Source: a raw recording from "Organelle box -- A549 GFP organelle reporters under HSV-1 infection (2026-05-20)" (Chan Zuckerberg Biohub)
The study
Live A549 human lung adenocarcinoma cells, each well carrying one GFP-tagged organelle marker, are left uninfected or infected with mCherry-tagged herpes simplex virus 1 at MOI 3 and imaged on a spinning-disk confocal every 3 h.

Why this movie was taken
It is one field of the uninfected control (well A5; 9 fields with this marker), for comparison with 16 infected fields from well B5. Fields of one well may overlap and are not independent replicates. Nobody chose it for what it shows; it may be uneventful. Top left: GFP-tagged RPL36, a ribosome marker, as the archive's maximum projection, which may not span the cells' whole depth. Top right: label-free phase, reconstructed from brightfield, one plane. Bottom left: the virus's mCherry channel, one plane; no virus was added here. Bottom right: Hoechst (DNA), one plane. Eight frames, 0 to 21 h, timed from virus addition to the infected wells; 0.349 µm per pixel. Cells can move, divide or detach unseen between frames. Fluorescence is reduced in size and shown at gamma 0.7 with fixed contrast; the brightest parts can saturate. Bleaching, drift and focus are uncorrected.

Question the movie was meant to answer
How do the ribosome marker, nuclei and cell layer look over 21 h without virus, as a baseline for the infected wells?

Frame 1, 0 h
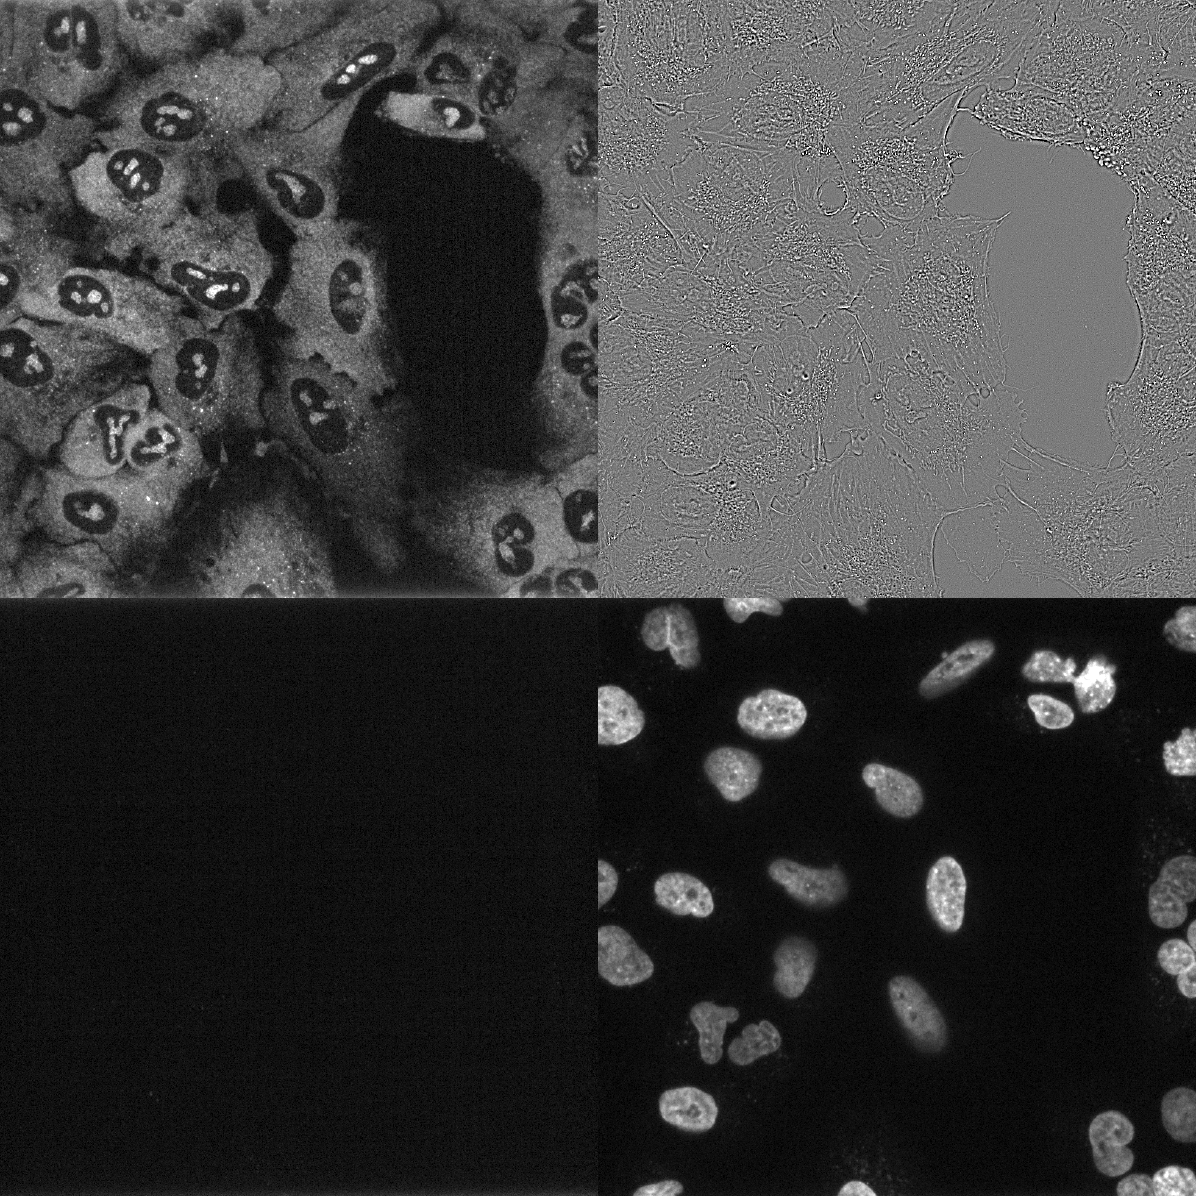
These uninfected A549 cells appear to be in interphase and making ribosomes: RPL36-GFP fills the cytoplasm and concentrates in several nucleoli per nucleus, leaving the nucleoplasm dark. That pattern follows the protein's normal route. RPL36, a large-subunit protein, is made in the cytoplasm, imported and assembled onto ribosomal RNA precursors in nucleoli, then exported within pre-60S particles to join translating ribosomes. The cytoplasmic signal therefore mostly reflects the ribosome pool and the nucleolar signal assembly, though tagged protein not yet in ribosomes probably contributes to both.

The cells form a spread, nearly continuous layer around a cell-free gap, with thin lamellae and fibre-like edges facing it, so border cells have room to migrate. Hoechst shows mostly smooth, oval nuclei with dark holes where nucleoli exclude DNA. Several are lobed or kidney-shaped, and a tight pair of lobed nuclei could be recent daughters or one binucleate cell. I see no clear mitotic figure. A brighter, irregular nuclear cluster near the gap's upper edge may mark stressed or crowded cells.

The mCherry channel is essentially dark, as expected without virus. In other work, HSV-1 reorganizes nucleoli, pushes chromatin to the nuclear margin and suppresses host protein synthesis; this field asks how much these features change without infection.

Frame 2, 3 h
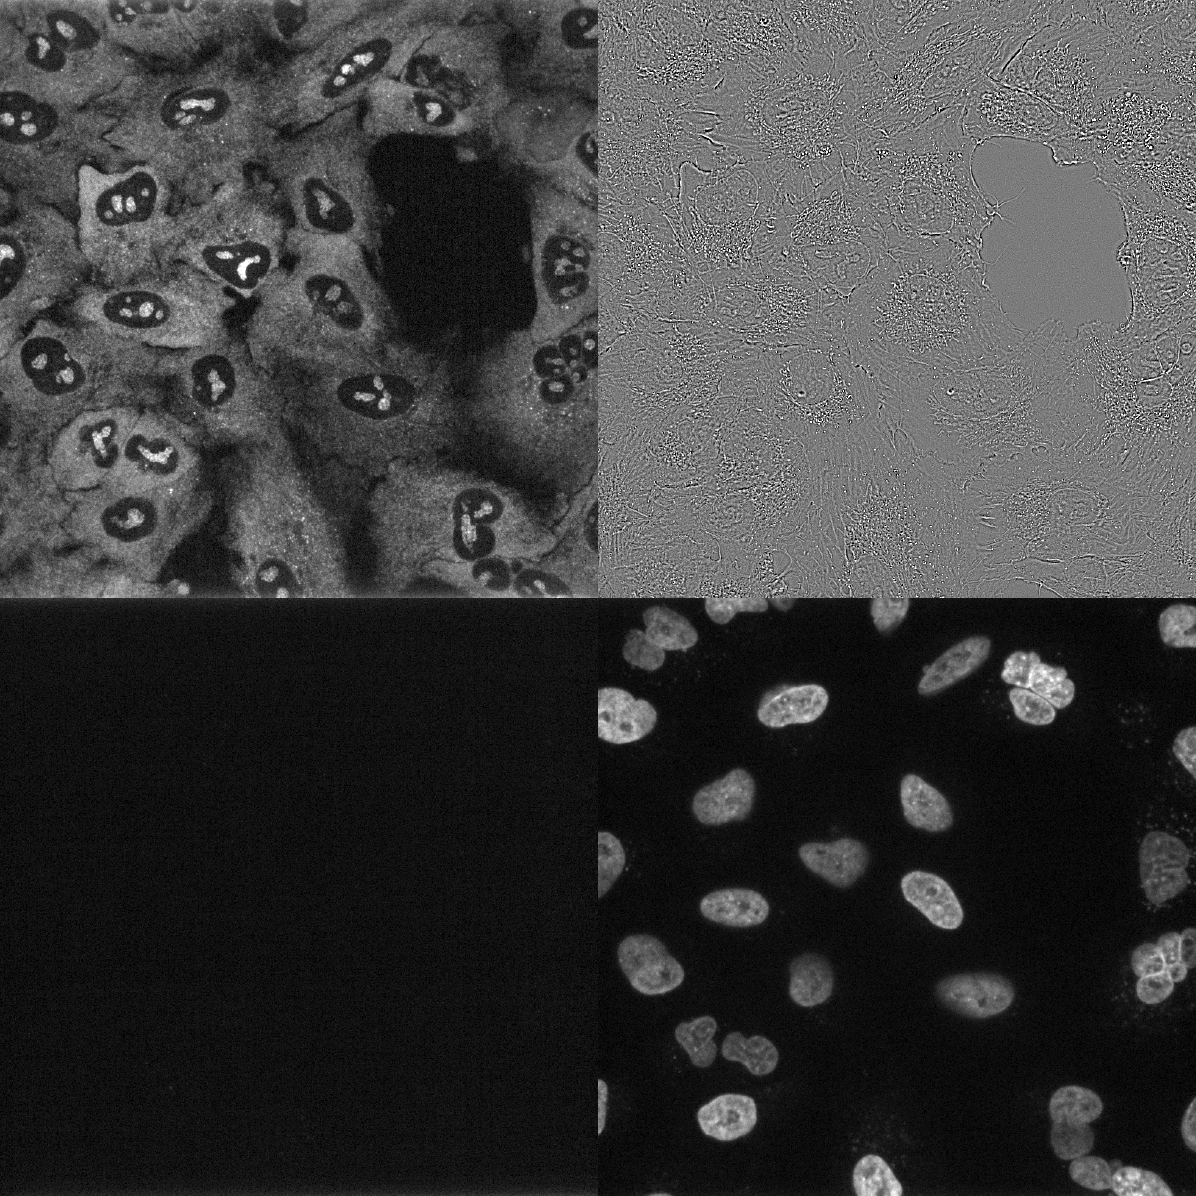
The border cells are closing the gap by spreading and migrating, with no division visible in these two frames. The open area has shrunk by nearly half, from about 5,400 to 3,000 µm², mostly because its lower part is now covered by thin RPL36-GFP-positive cytoplasm, while the left and right borders moved much less. Actin-driven lamellae probably drive this. A lower border cell's nucleus has turned and shifted about 20 µm toward the former space, so the cell body is following its edge. The bright cell at the upper rim has dimmed toward its neighbours but is still somewhat brighter, probably because it flattened, thinning its cytoplasm, rather than lost ribosomes.

RPL36 still marks distinct nucleoli, so ribosome assembly probably continues. Several nucleoli changed shape or apparent number, through fusion or nuclear rotation. The irregular nuclear cluster is smoother and less bright, which argues against ongoing apoptosis. The lobed pair stays together; at 0 h each nucleus already sat in its own rounded cytoplasm, and a faint seam still runs between them, favouring two cells, perhaps sisters, over one binucleate cell. A cluster of small nuclei at the right also persists, each with nucleoli, perhaps from faulty mitosis. Such shapes therefore occur without virus.

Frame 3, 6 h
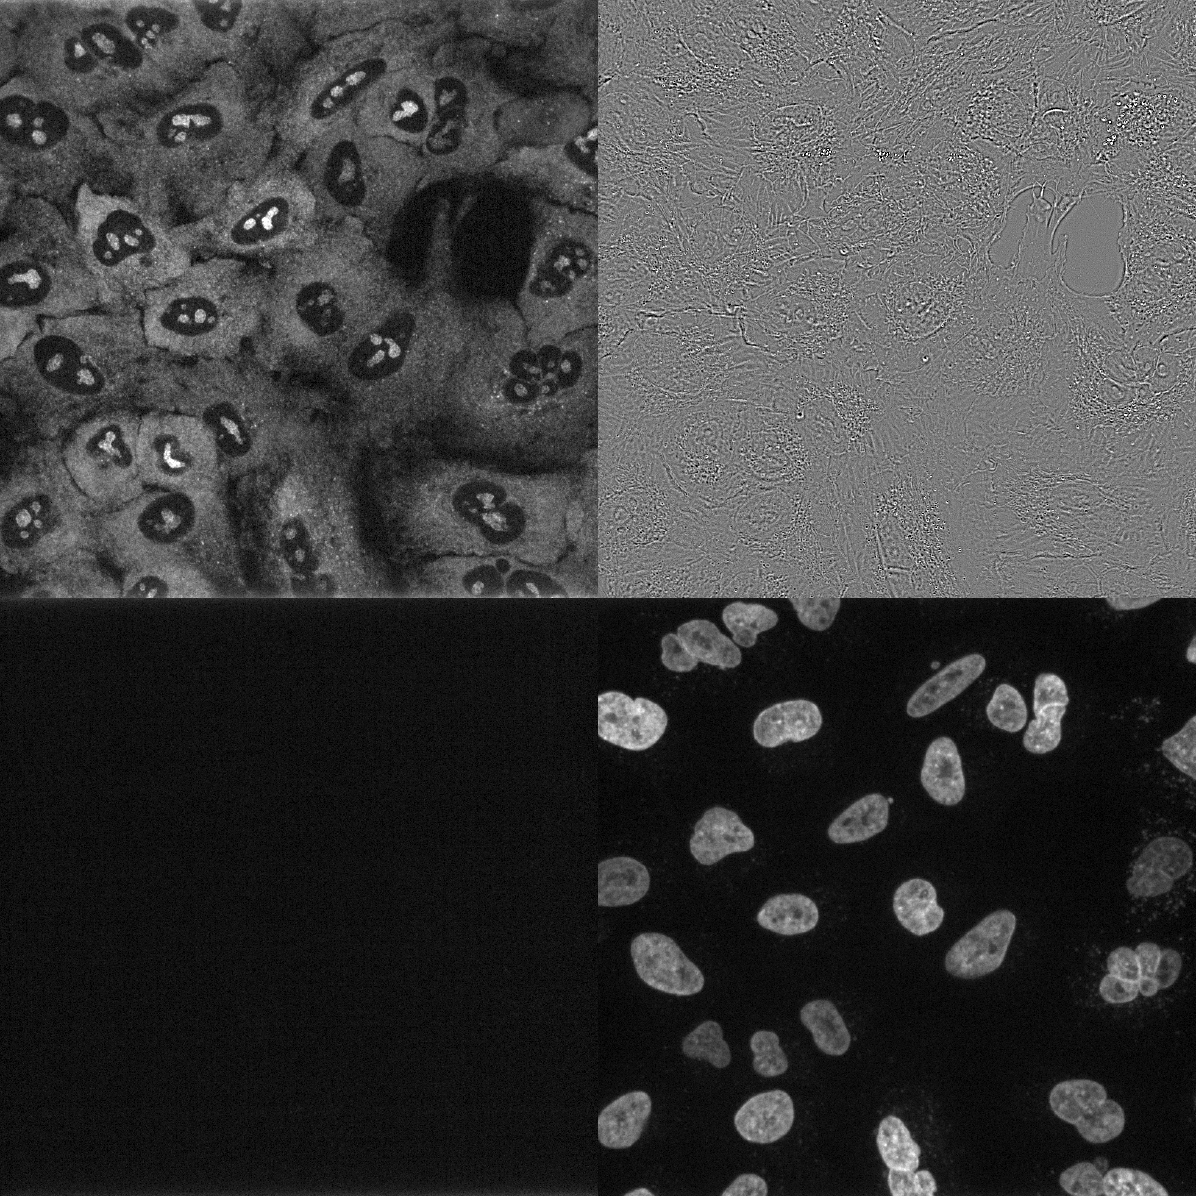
The border cells are still closing the gap, now from above and below. The lower and upper margins have advanced, and thin RPL36-GFP-positive cytoplasm bridges the space, splitting it into two smaller openings that together cover about 1,100 µm², roughly a third of the area at 3 h. The side borders moved less. This bridge is probably a lamella that met the opposite edge; 3 h sampling hides which side sent it. The large nucleus of the cell below the gap has turned and moved toward it, so the cell body is still following its leading edge.

The lobed pair are now plainly two cells: a clear border separates their cytoplasm and each nucleus sits in its own rounded territory, as expected of recent sisters that have finished parting. At the upper rim, the clustered nuclei have also parted into one oval and one lobed nucleus.

The multilobed cluster at the right persists, and a small DNA body sits beside one elongated nucleus, possibly a micronucleus, common in chromosomally unstable tumour cells. Nucleoli remain bright and distinct in most nuclei, and no mitosis is visible.

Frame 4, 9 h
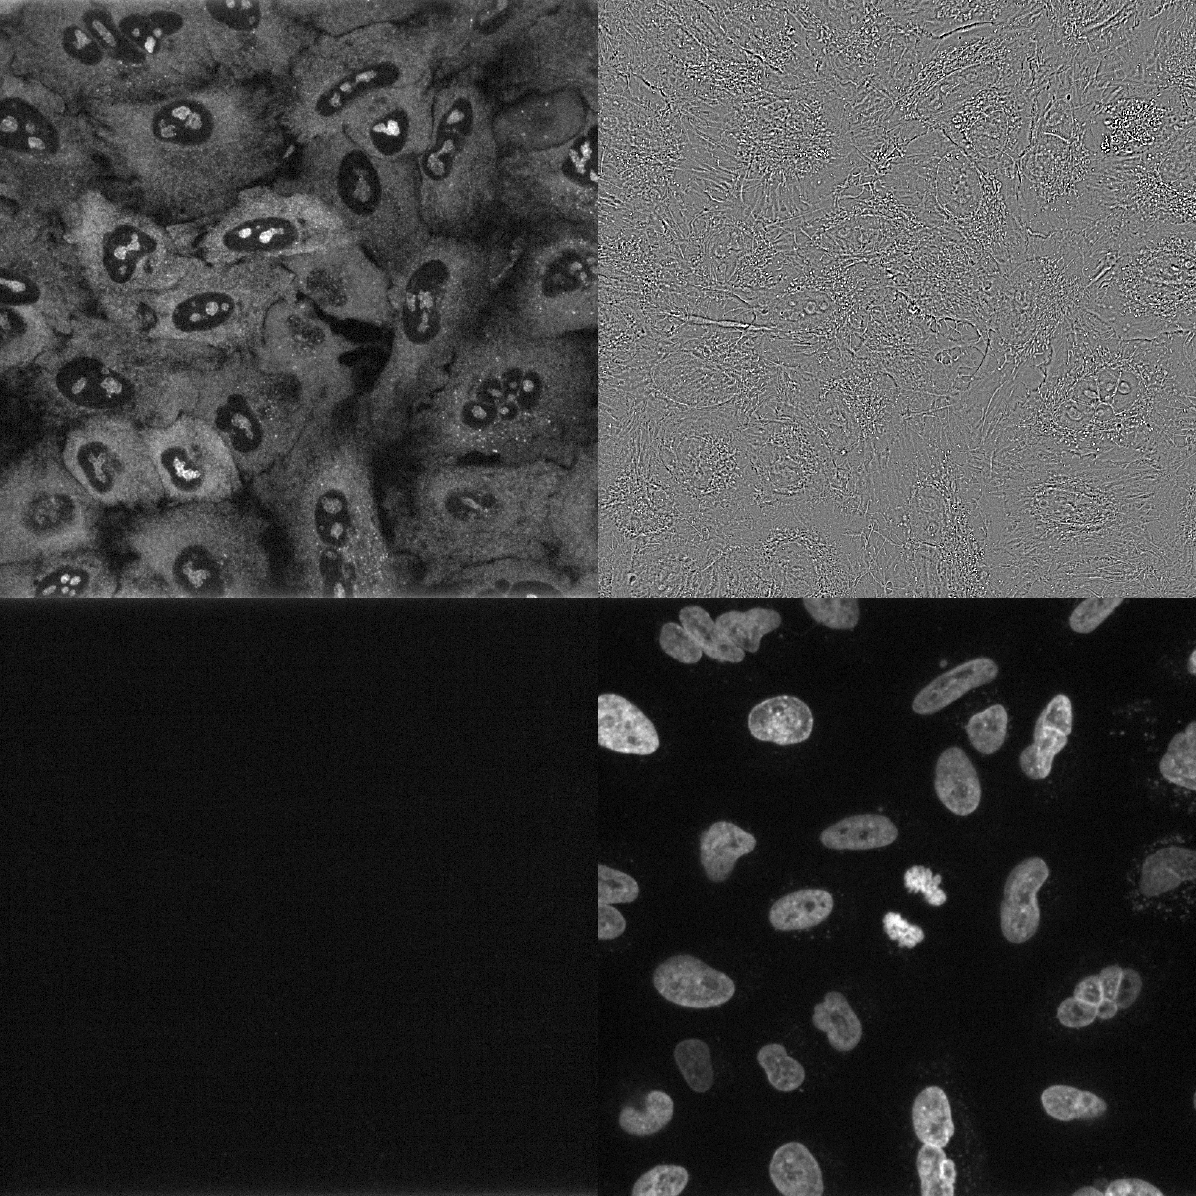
A cell in the middle of the layer has divided. Its lobed nucleus at 6 h is replaced by two compact, bright, knobbly chromosome masses lying roughly parallel, so it is in late anaphase or telophase. Both masses sit in RPL36-rich cytoplasm, and neither shows the bright nucleoli seen in interphase neighbours. This fits the known mitotic shutdown of ribosomal RNA transcription and nucleolar disassembly; existing ribosomes are shared between the daughters.

Two other nuclei, at the lower left and lower right, have shrunk in the Hoechst plane and lost most of their nucleolar RPL36, with weaker exclusion from the nucleoplasm, though their chromatin is not condensed. They may be entering mitosis: in synchronized chicken cells the nuclear barrier weakens before chromosomes visibly condense [PMC8823707]. Thicker cytoplasm over a tilted nucleus could look similar. Above and to the left of the dividing cell, one nucleus is rounder, with coarser chromatin but intact nucleoli, possibly approaching prophase.

The original gap is now covered. The large elongated nucleus from below its margin has moved up into the former opening, so that border cell migrated in bodily. A smaller RPL36-poor opening has appeared beside the dividing cell, probably where this neighbour left and mitotic retraction loosened contacts. The multilobed cluster persists. Uninfected cells can therefore lose nucleolar RPL36 around mitosis, a useful control for infection.

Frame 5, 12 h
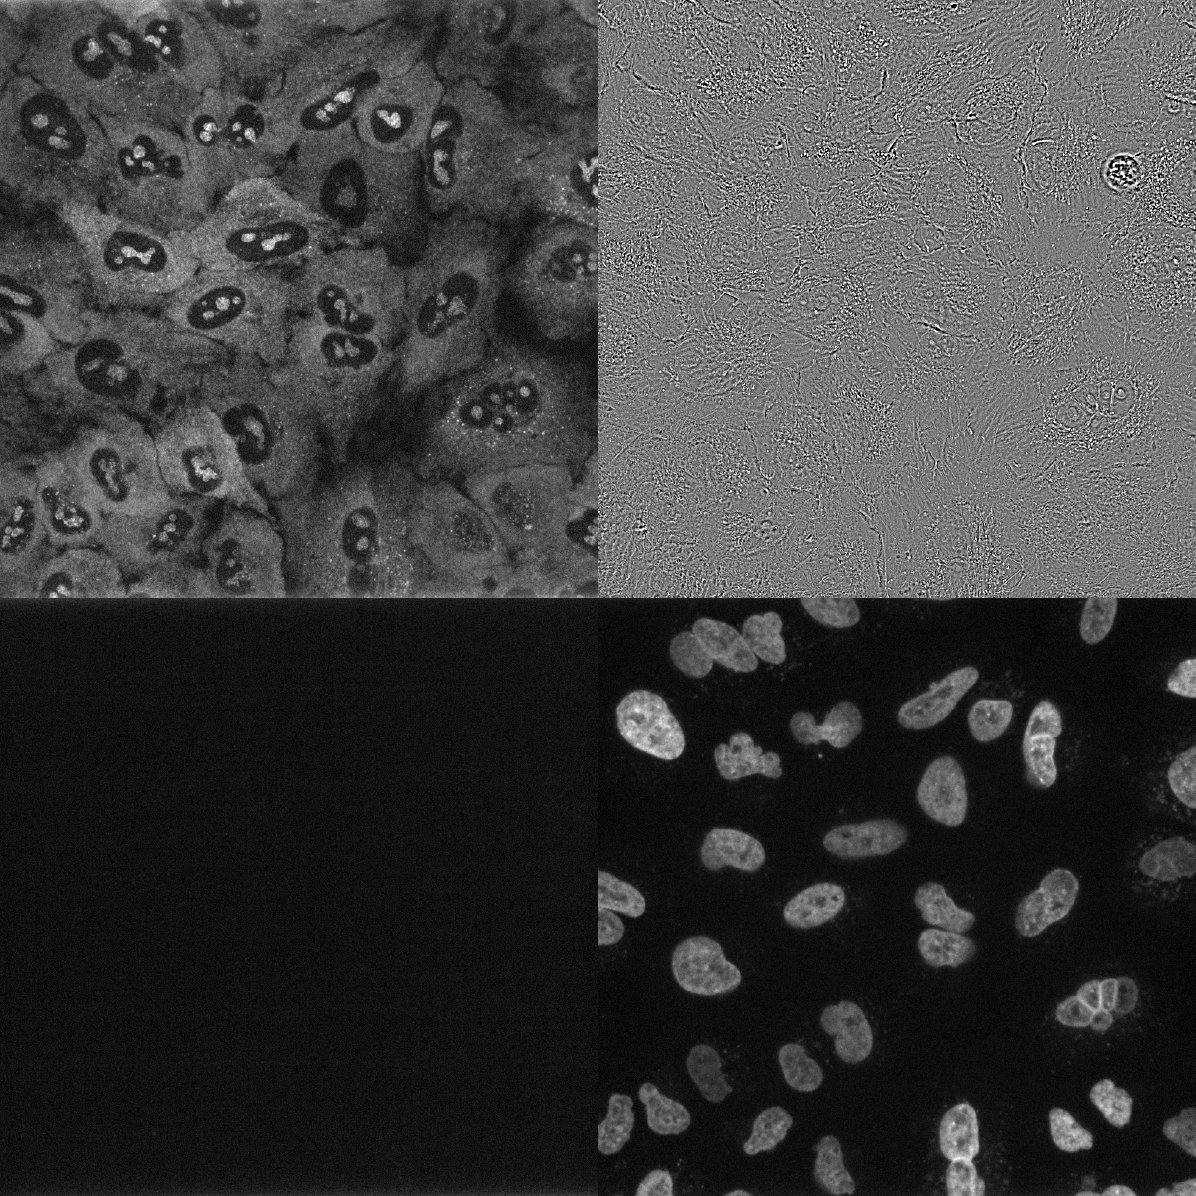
The layer is proliferating, and divided cells are rebuilding their nucleoli. The two condensed chromosome masses seen at 9 h are now a close pair of nuclei with decondensed chromatin and bright RPL36 nucleoli, so ribosome assembly has probably resumed within 3 h, as expected when ribosomal RNA transcription restarts after mitosis. The suspected prophase nucleus is gone; two lobed nuclei with several nucleoli now occupy that area, supporting that reading and an unseen division. Their lobes, and a DNA speck beside one, suggest uneven nuclear reassembly or chromosome missegregation.

Both nuclei that faded at 9 h have given way to pairs, so their fading probably was mitotic entry. The lower-right pair are compact, separated by a new cell border, with only faint, speckled RPL36 foci and weak nuclear exclusion: young daughters whose nucleoli and nuclear sorting are still recovering. At the lower left a second nucleus, whose nucleoli were bright at 9 h, seems also to have become two.

Above the central sisters, one undivided nucleus has lost nucleolar RPL36 down to cytoplasmic level while its nucleoplasm stays dark, so reduced ribosome assembly, or a nucleolus outside the projection, can mimic part of the mitotic look. The small opening has largely closed. The multilobed cluster persists. At the upper right a rounded granular body without a Hoechst nucleus lies near where a nucleus-free, granule-packed patch of cytoplasm sat from 3 to 9 h; it may be that fragment, detached.

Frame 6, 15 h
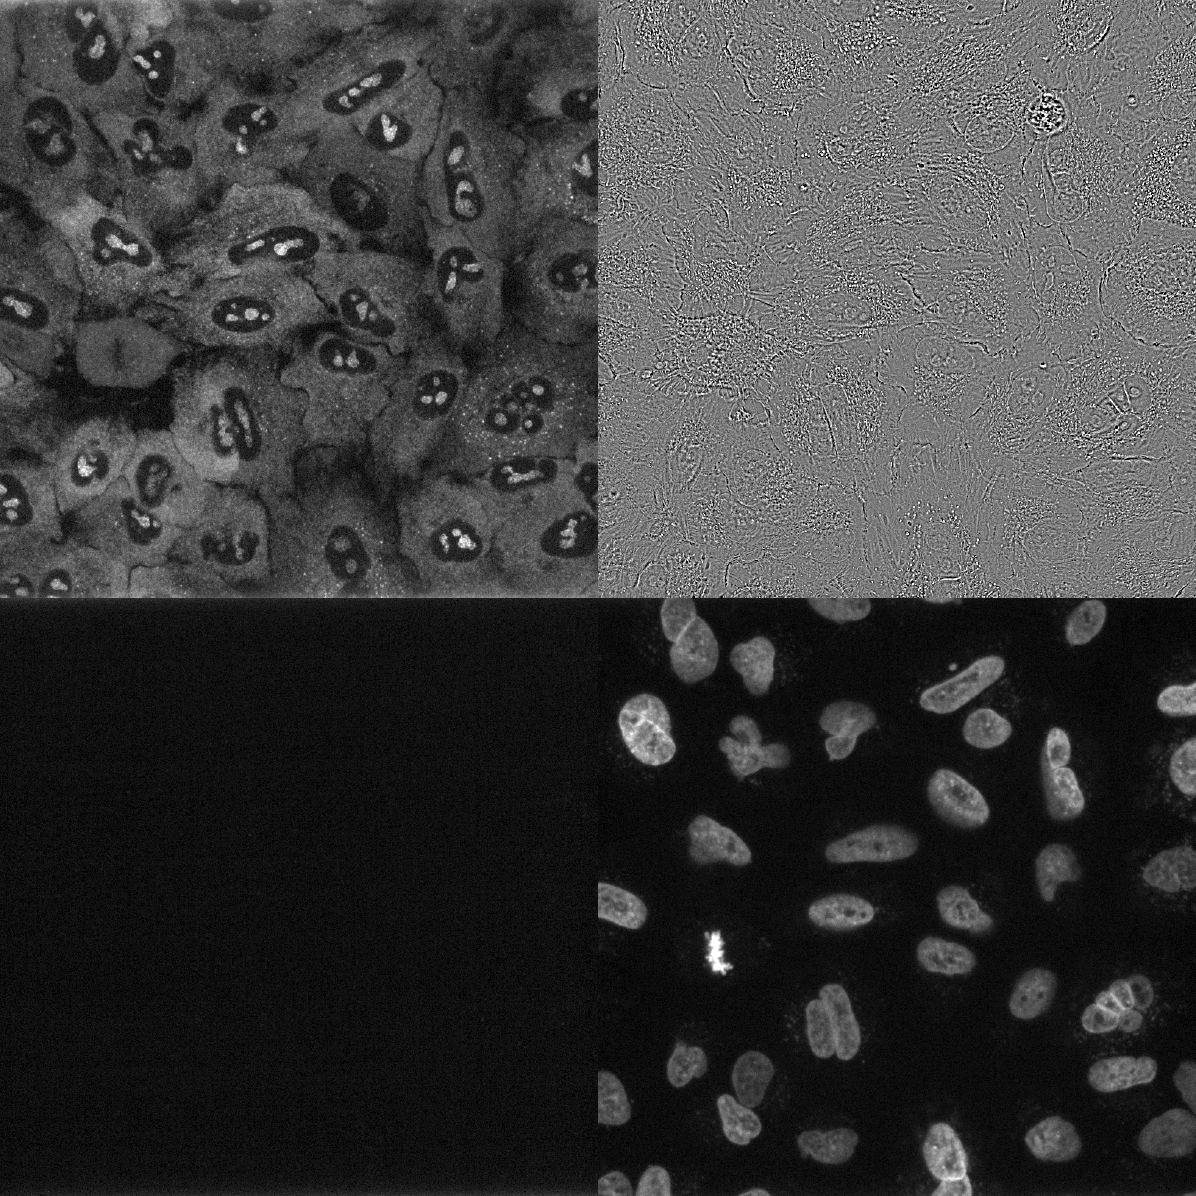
Another cell has entered mitosis. The large kidney-shaped nucleus at left-centre has been replaced by a compact, ragged chromosome plate, consistent with metaphase seen edge-on. RPL36-GFP fills the cell around the chromosomes and shows no bright nucleoli, as expected after nuclear-envelope and nucleolar breakdown. A new RPL36-poor space of about 300 µm² beside it probably reflects retraction as the cell rounds, as happened around the 9 h division.

The two presumed young daughters near the lower right now have bright nucleoli and dark nucleoplasm, which supports the 12 h reading: ribosome assembly and nuclear sorting have recovered within 3 h. The sisters from the 9 h division have moved slightly apart. To their right, the cell that migrated into the gap has probably divided: its single nucleus, about 350 to 400 µm² since 0 h and bilobed at 12 h, has given way to two of about 210 to 220 µm², well apart in separate cells and both with bright nucleoli. The division itself fell between frames.

The undivided nucleus above the sisters still has only faint nucleolar RPL36. The multilobed cluster persists, and a large nucleus at the left has bright creases, probably envelope folds. The rounded body has apparently shifted and still lacks a clear nucleus, favouring loosely attached debris or a cell fragment. The mCherry channel stays dark.

